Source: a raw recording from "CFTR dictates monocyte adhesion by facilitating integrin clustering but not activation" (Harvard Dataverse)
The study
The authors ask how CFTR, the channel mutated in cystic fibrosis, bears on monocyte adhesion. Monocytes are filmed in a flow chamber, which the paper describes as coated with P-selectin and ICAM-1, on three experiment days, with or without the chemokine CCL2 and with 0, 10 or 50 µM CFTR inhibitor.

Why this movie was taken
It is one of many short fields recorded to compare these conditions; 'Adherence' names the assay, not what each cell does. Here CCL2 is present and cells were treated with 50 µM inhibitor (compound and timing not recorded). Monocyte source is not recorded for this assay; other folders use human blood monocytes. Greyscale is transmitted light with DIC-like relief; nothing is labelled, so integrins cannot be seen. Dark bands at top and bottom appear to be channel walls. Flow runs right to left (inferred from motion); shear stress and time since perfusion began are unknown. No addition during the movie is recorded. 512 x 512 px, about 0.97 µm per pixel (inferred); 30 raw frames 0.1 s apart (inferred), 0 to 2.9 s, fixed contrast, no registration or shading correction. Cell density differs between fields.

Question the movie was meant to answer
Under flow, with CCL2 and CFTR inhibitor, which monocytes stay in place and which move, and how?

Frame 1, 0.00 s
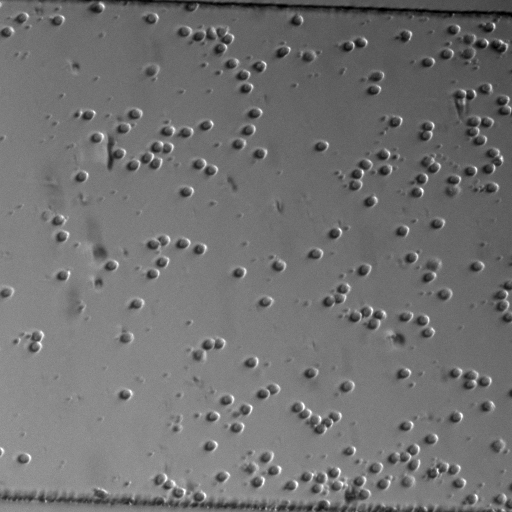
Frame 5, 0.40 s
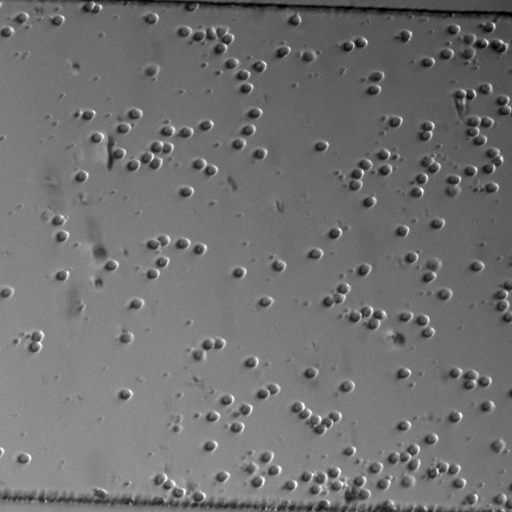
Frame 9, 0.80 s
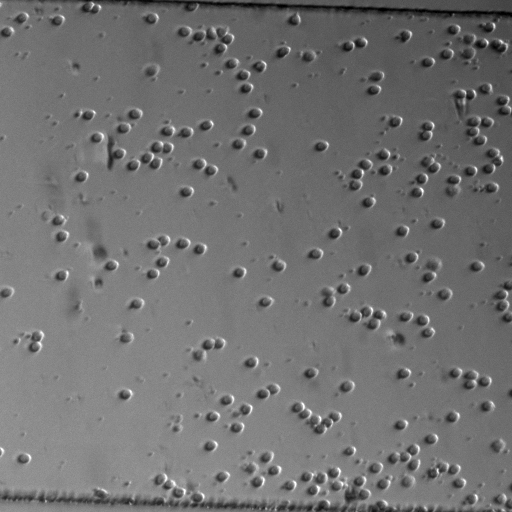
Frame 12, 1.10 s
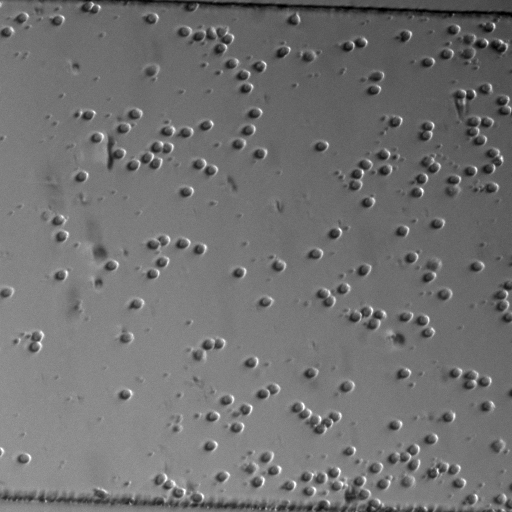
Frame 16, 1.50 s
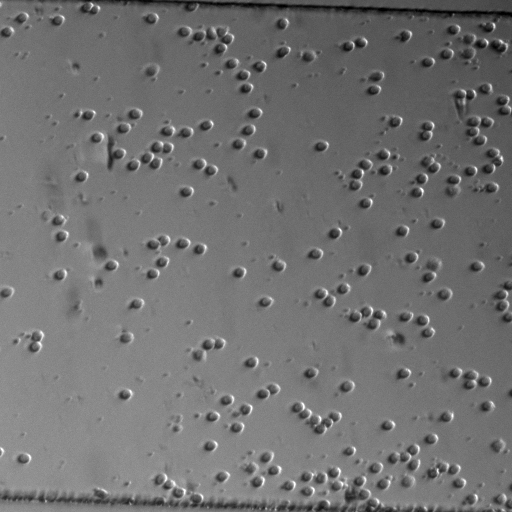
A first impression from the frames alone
The monocyte's drawn-out point faces the wall rather than upstream, and is lost as the cell slips. The frames show a cell drawn into a point toward the side wall up to about 1.1-1.2 s. It then slips about 8 µm downstream by 1.40 s, rounds up and brakes. A tether loaded by flow normally trails upstream, so a point directed across the flow is unexpected. I infer an adhesion to the side wall or its corner, or an active membrane process, which held the cell sideways until it gave way. Shape and slip could also share one cause, such as the whole cell peeling away. The geometry is fairly clear at this resolution; the identity of the point is a guess.

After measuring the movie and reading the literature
Monocyte's wall-facing point precedes a sideways slip
One white blood cell beside the channel wall grew a small point towards that wall for about a second, then slipped downstream and stepped away from the wall, as if a sideways hold had let go; this was seen once, and what held it is unknown.

What this movie cannot test comes first: whether the point bore load, what it was made of and what it touched. The cells are unlabelled, the wall's penumbra hides the tip, and 10 frames/s with motion blur cannot order retraction and slip. This is one event in one cell.

That monocyte, beside the upper wall, does carry a point directed mainly at the wall. It is cell structure rather than shadow: it stands well above the same pixels after the cell has left, and the field does not drift. At the start the cell is nearly round. Over 1.1 s the point strengthens while the cell creeps about 2.4 px downstream. It leans upstream, about 64 degrees from the flow axis. The visible tip creeps with the body. At 1.2-1.3 s tip and body move together with the point at full height, and it collapses over the next 0.1-0.3 s, so retraction is mainly during the slip. That partly meets the reader's own refutation test.

The first reader missed a sideways step. The lower edge stays within 0.3 px for 1.3 s, then moves 4.6 px away from the wall in 0.3 s as the cell slips about 12 px downstream. In any five-frame span the target moves sideways 5.7 px. None of 62 other tracked movers in six movies exceeds 2.4 px, and of 13 other movers near the upper wall 12 stay within 1.1 px, with a colliding pair at 2.5 px. The same tracker finds the target when it is pasted into an interior site, at 4.8 px. By net displacement over the movie it is less distinctive, about 3 px against 2.4 px, because it drifts back. I infer release of a hold with a sideways component.

Several results go against a side-wall tether. The tip is not pinned. A second spike grows after the slip, about 10 px from the wall line. Two other cells with wall-side projections, one 27 px from the wall, make no sideways step. A fixed smudge under the site could have been a snag.

The nearest known result, PMC4474963, has a bonded pseudopod swinging a neutrophil perpendicular to flow, with detachment and retraction in vivo; PMC4928115 shows jumps when tethers break. Left as new is only the setting: a monocyte, a short transient point, a side wall. The record does not mention it; the paper could not be opened. Nothing here bears on CFTR or CCL2.

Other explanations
(a) Protrusion (bleb, ruffle or uropod) carried or rotated into profile, incidental to the hold, about 30%. FOR: gradual growth, moves with the body, second spike, two projecting cells without a step. AGAINST: does not itself explain a sideways step coincident with collapse.
(b) Specific tether to the side wall or corner, as the reader inferred, about 15%. FOR: direction, proximity, recoil away from the wall. AGAINST: tip not pinned, contact unresolved, second spike away from the wall.
(c) Snag on a surface deposit, a few per cent alone, compatible with the best explanation. A fixed dark smudge, about -8 to -12 grey levels, remains at (299, 20); four other vacated sites show none. Its edge at x = 302-305 had the same brightness before the slip, favouring pre-existing dirt; a footprint is not excluded.
(d) Wall shadow, relief, drift, averaging or excerpting: under 3% for the point and step. Raw frames were used, without drift. The double edge in frame 14 is consistent with blur, relief may bias the angle, and the 2.9 s excerpt hides what came before.

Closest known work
Nearest: PMC4474963 (opened, passages read): simulated neutrophils with pseudopods on P-selectin; while the pseudopod is bonded the body swings perpendicular to flow, qualitatively matched in vivo, with detachment and rapid retraction. Same: crosswise movement with a bonded protrusion, release, retraction. Differs, and all that is left as new: a monocyte, a short point that appears within a second, beside a side wall.
PMC4928115 (opened, passages read): breaking of load-bearing tethers gives forward microjumps of mouse neutrophils on P-selectin; includes cells rolling on side walls. Differs: labelled, trailing tethers, no crosswise point.
PMC8230032 (opened, passages read): tether review; breakage gives jumps of about 2 µm, and tethers retract.
PMC3656870 (abstract only): THP-1 monocyte tethers on VCAM-1 by AFM.
PMC3110418 (abstract only): lateral displacement of rolling cells on asymmetric receptor patterns.
PMC13685610 (opened, passages read): same group's follow-up; cites actin in tethers, nothing on this event in the passages read.

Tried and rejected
Farthest-mask-pixel tip finding followed the relief axis, so row-wise peaks against a before/after background were used. Automatic point-finding mostly picked up adjacent debris and missed the target in early and mid frames, so it gives no population frequency. Template tracking was unreliable for several cells; a first track run printed nothing and was redone. The first mover tracking missed the target, and one of five near-wall edge controls failed; both were replaced in a check by a near-wall background, which does find the target, and by the pasted-target control. Tracks still omit cells that leave or merge, and near-wall tracking covers the upper wall only.

